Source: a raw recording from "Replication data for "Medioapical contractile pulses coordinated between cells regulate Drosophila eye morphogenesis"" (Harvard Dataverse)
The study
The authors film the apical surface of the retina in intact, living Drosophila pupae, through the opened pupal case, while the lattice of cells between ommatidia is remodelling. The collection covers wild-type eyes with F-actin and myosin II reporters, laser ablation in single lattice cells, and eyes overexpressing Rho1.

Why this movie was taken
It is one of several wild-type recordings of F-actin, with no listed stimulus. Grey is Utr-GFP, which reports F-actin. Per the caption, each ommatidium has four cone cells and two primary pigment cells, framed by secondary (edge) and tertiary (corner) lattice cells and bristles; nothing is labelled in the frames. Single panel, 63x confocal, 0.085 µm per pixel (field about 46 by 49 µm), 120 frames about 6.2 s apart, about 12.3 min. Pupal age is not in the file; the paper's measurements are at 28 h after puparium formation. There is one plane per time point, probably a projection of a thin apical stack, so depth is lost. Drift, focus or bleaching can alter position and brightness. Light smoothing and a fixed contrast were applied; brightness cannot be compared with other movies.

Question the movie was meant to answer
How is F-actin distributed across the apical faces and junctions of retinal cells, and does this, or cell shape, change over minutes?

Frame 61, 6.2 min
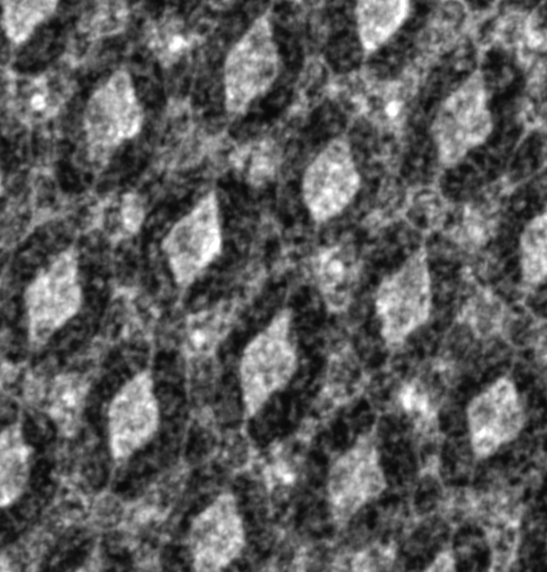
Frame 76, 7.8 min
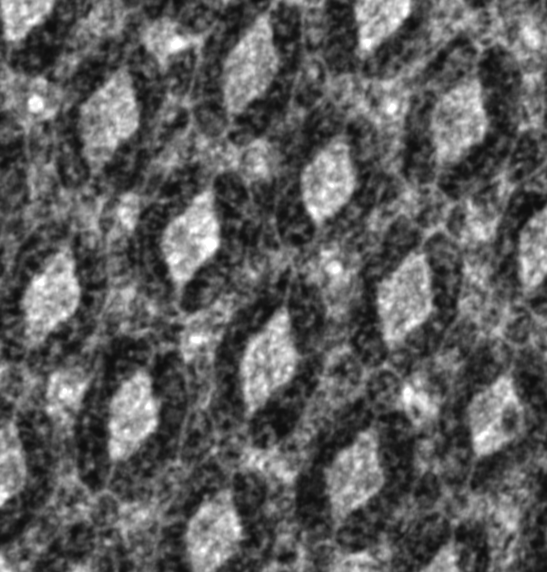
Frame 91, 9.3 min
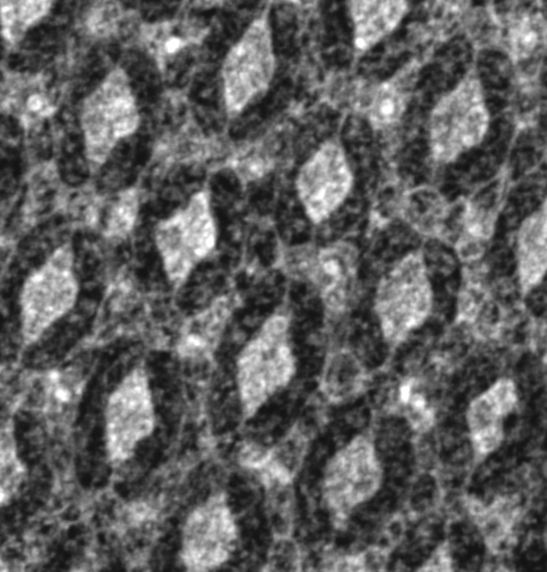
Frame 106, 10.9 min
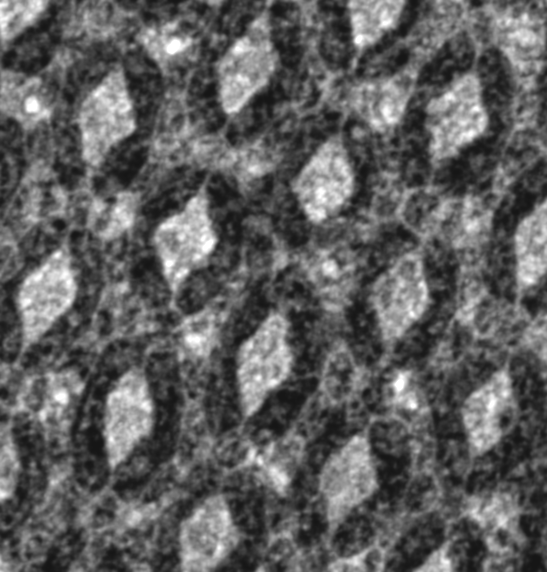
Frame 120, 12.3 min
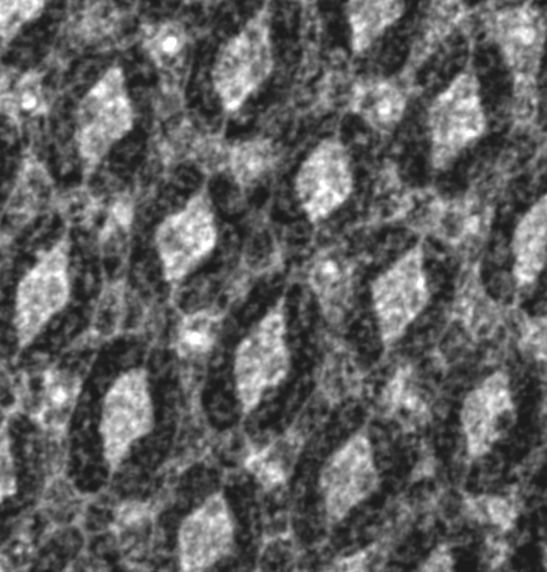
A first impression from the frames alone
A long-lived F-actin gap opens in one cone quartet, breaks through the rim, and the rim re-forms around a still-empty interior. Seen in frames: a roughly 1 µm F-actin-poor spot appears by about 7 min, is a sharp hole by 8.1-8.8, joins the primary pigment cell's sparse face as a notch near 9.3-10.1, and is enclosed again by a thin rim from about 10.5 while the inside stays poor. Inference: rim and inner web recover separately, so the margin belt and the apical web are probably maintained independently. A vesicle, an apical dimple or an overlapping primary cell lobe could also hold the web open. Neighbouring quartets stay filled, which argues against a global focus change.

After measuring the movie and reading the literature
Actin gaps open in fly eye cone cells
In the developing fly eye, a patch about the size of one cone cell's surface can lose its actin mesh for minutes; such gaps were found in 5 of 33 four-cell groups in three normal eyes and 12 of 13 in two eyes with extra Rho1, but one flat image cannot show whether the actin is lost or the surface has moved in depth.

First, what could not be tested. The deposit has one plane per time point, with no z-stack, membrane, junction or myosin marker, so actin loss cannot be told from an apex moving in depth. The Rho1 comparison is two eyes against three, unmatched in age, zoom and contrast. The source article could not be read.

Each ommatidium is capped by four cone cells with a dense apical F-actin web. The reader saw a gap open in one quartet, and it is there. From about 5 min one corner dims from about 160 to 30 grey levels by 9 min, to about the level of the actin-poor pigment face, while the web beside it changes little. It reaches 1.3 um2, is local, and follows no splice or focus step.

The rim story needs softening. Rim contrast falls from about 50 to 13-19 near 9-10 min against a noise limit of 11, then recovers to 32-41 while the interior stays dark. So the rim nearly vanishes rather than demonstrably breaking. One measure has it bowing outward by 0.4 um; two quartet-centred measures give almost no shift. Rim and web recover at different times in this one event, but both dimmed, so independent maintenance is not shown.

The same detector finds gaps in 5 of 33 wild-type quartets (5 events, three eyes) and 12 of 13 Rho1 quartets (26 events, two eyes), about 0.1 versus 1.0 events per quartet per 10 min. The excess is fourfold at the loosest threshold and fifteenfold at the strictest. Added noise does not change the Rho1 counts. At least four of the 26 events come from edge, blurred or disc-like cases.

In the clearest Rho1 case a polygonal face empties in about a minute, stays outlined, and refills over several minutes. Refilling is not universal: by eye it was clear in 4 of 7 Rho1 strips, and the target gap did not refill. A threshold edge measure moved inward in 15 of 17 Rho1 events, probably because the rims are faint; it speaks against a general outward bulge.

My reading, about 60% likely, is that a cone cell loses its medioapical web while a thin outline stays, as an extreme relaxation or bleb-like loss of cortex. Projection could produce a similar picture if one apex dimpled or domed out of the slice (about 25%). Averaging over frames did not create it, since it is visible in single frames.

Pulsatile medial myosin in cone cells is already published (PMC8180261). What seems new is the clearing of F-actin in about one cell's area and its higher count in these Rho1 eyes. Cause, and identity of the WT and Rho1 events, remain untested.

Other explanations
1. Depth change: the apex of one cell domes or dimples out of the imaged slice (about 25%). For: a single projected plane with depth lost; several Rho1 quartets at the curved eye edge blur or darken. Against: neighbours and rim stay visible in the same plane, and the clearest Rho1 gap has sharp seams. Not excluded.
2. Vacuole or object at the apex (about 8%). For: a very dark, round disc in Rho1 eye 1, upper right, about frames 101-170, counted as one of the 26 events. Against: in a check the gap is polygonal and refills diffusely.
3. Overlap by a primary pigment-cell lobe (about 4%). For: the notch stage at 9.3-10.1 min. Against: the target gap starts as an enclosed spot with a rim outside it.
4. Noise, bleaching, global focus or drift (about 3%). Against: local, lasts more than 20 frames, no matching step.
5. Reporter leaves while actin remains: untestable here.

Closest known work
Nearest: PMC8180261 (opened by keyword). Live imaging shows pulsatile apical-medial MyoII meshworks in cone cells. Same: the cone-cell medial network is dynamic. Left as new: local clearing of F-actin to pigment-face level in about one cell's corner, its count in three WT eyes, and its higher count in two Rho1 eyes. I read only the keyword passages.
PMC12848579 (opened by keyword): apical F-actin in pupal eye pigment cells; cites medial pulsing in lattice and primary cells; cone cells excluded from its analyses because the driver was inconsistent there.
PMC5443664 (opened by keyword): cone-cell shape and cortical tension, junction focus, imaging every 10 min.
PMC3174941 (abstract only): DRhoGEF2 overexpression prolongs contraction in amnioserosa pulsations.
PMC6056535, PMC12139798 (abstracts only): blebbing when the cortex is weak, detached or ruptured; a lead only.
PMC8908789 requested but closed.

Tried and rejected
- Edge displacement, steepest fall: WT went outward by 0.1-0.2 um in 3 of 5 and was flat in 2; in most Rho1 events it jumped to the inner edge of the gap, so rejected for Rho1, though three Rho1 eye 1 events went out 0.4-0.6 um.
- Edge displacement, 30% threshold: WT 2 slightly positive, 1 zero, 2 negative, median 0.00; Rho1 15 of 17 negative. The printed p-values for Rho1 (9.5e-5, 0.001) point inward and include missing values. I attribute the inward jump to faint rims falling below threshold, but this is not proven, and it counts against general expansion.
- Automatic seeding missed the target quartet; seeds were picked by hand, not blind to genotype.
- Added noise left Rho1 counts at 13 and 13; signal-to-noise was 9.0-11.6 WT, 12.3-12.8 Rho1. This excludes noise, not differences of age, zoom, tilt or contrast.
- The 26 Rho1 events are not all equal: Rho1 eye 3 quartet 2 (2 events) lies at the dark eye edge, Rho1 eye 1 quartet 5 (1 event) is blurred and fragmented, and one event is the round disc near the frame border. These were not removed.
- The detector can split or double-count a moving gap; its end time is not a test of refilling.
- That gaps lie in cone-cell corners was judged by eye, not tested against cell outlines.

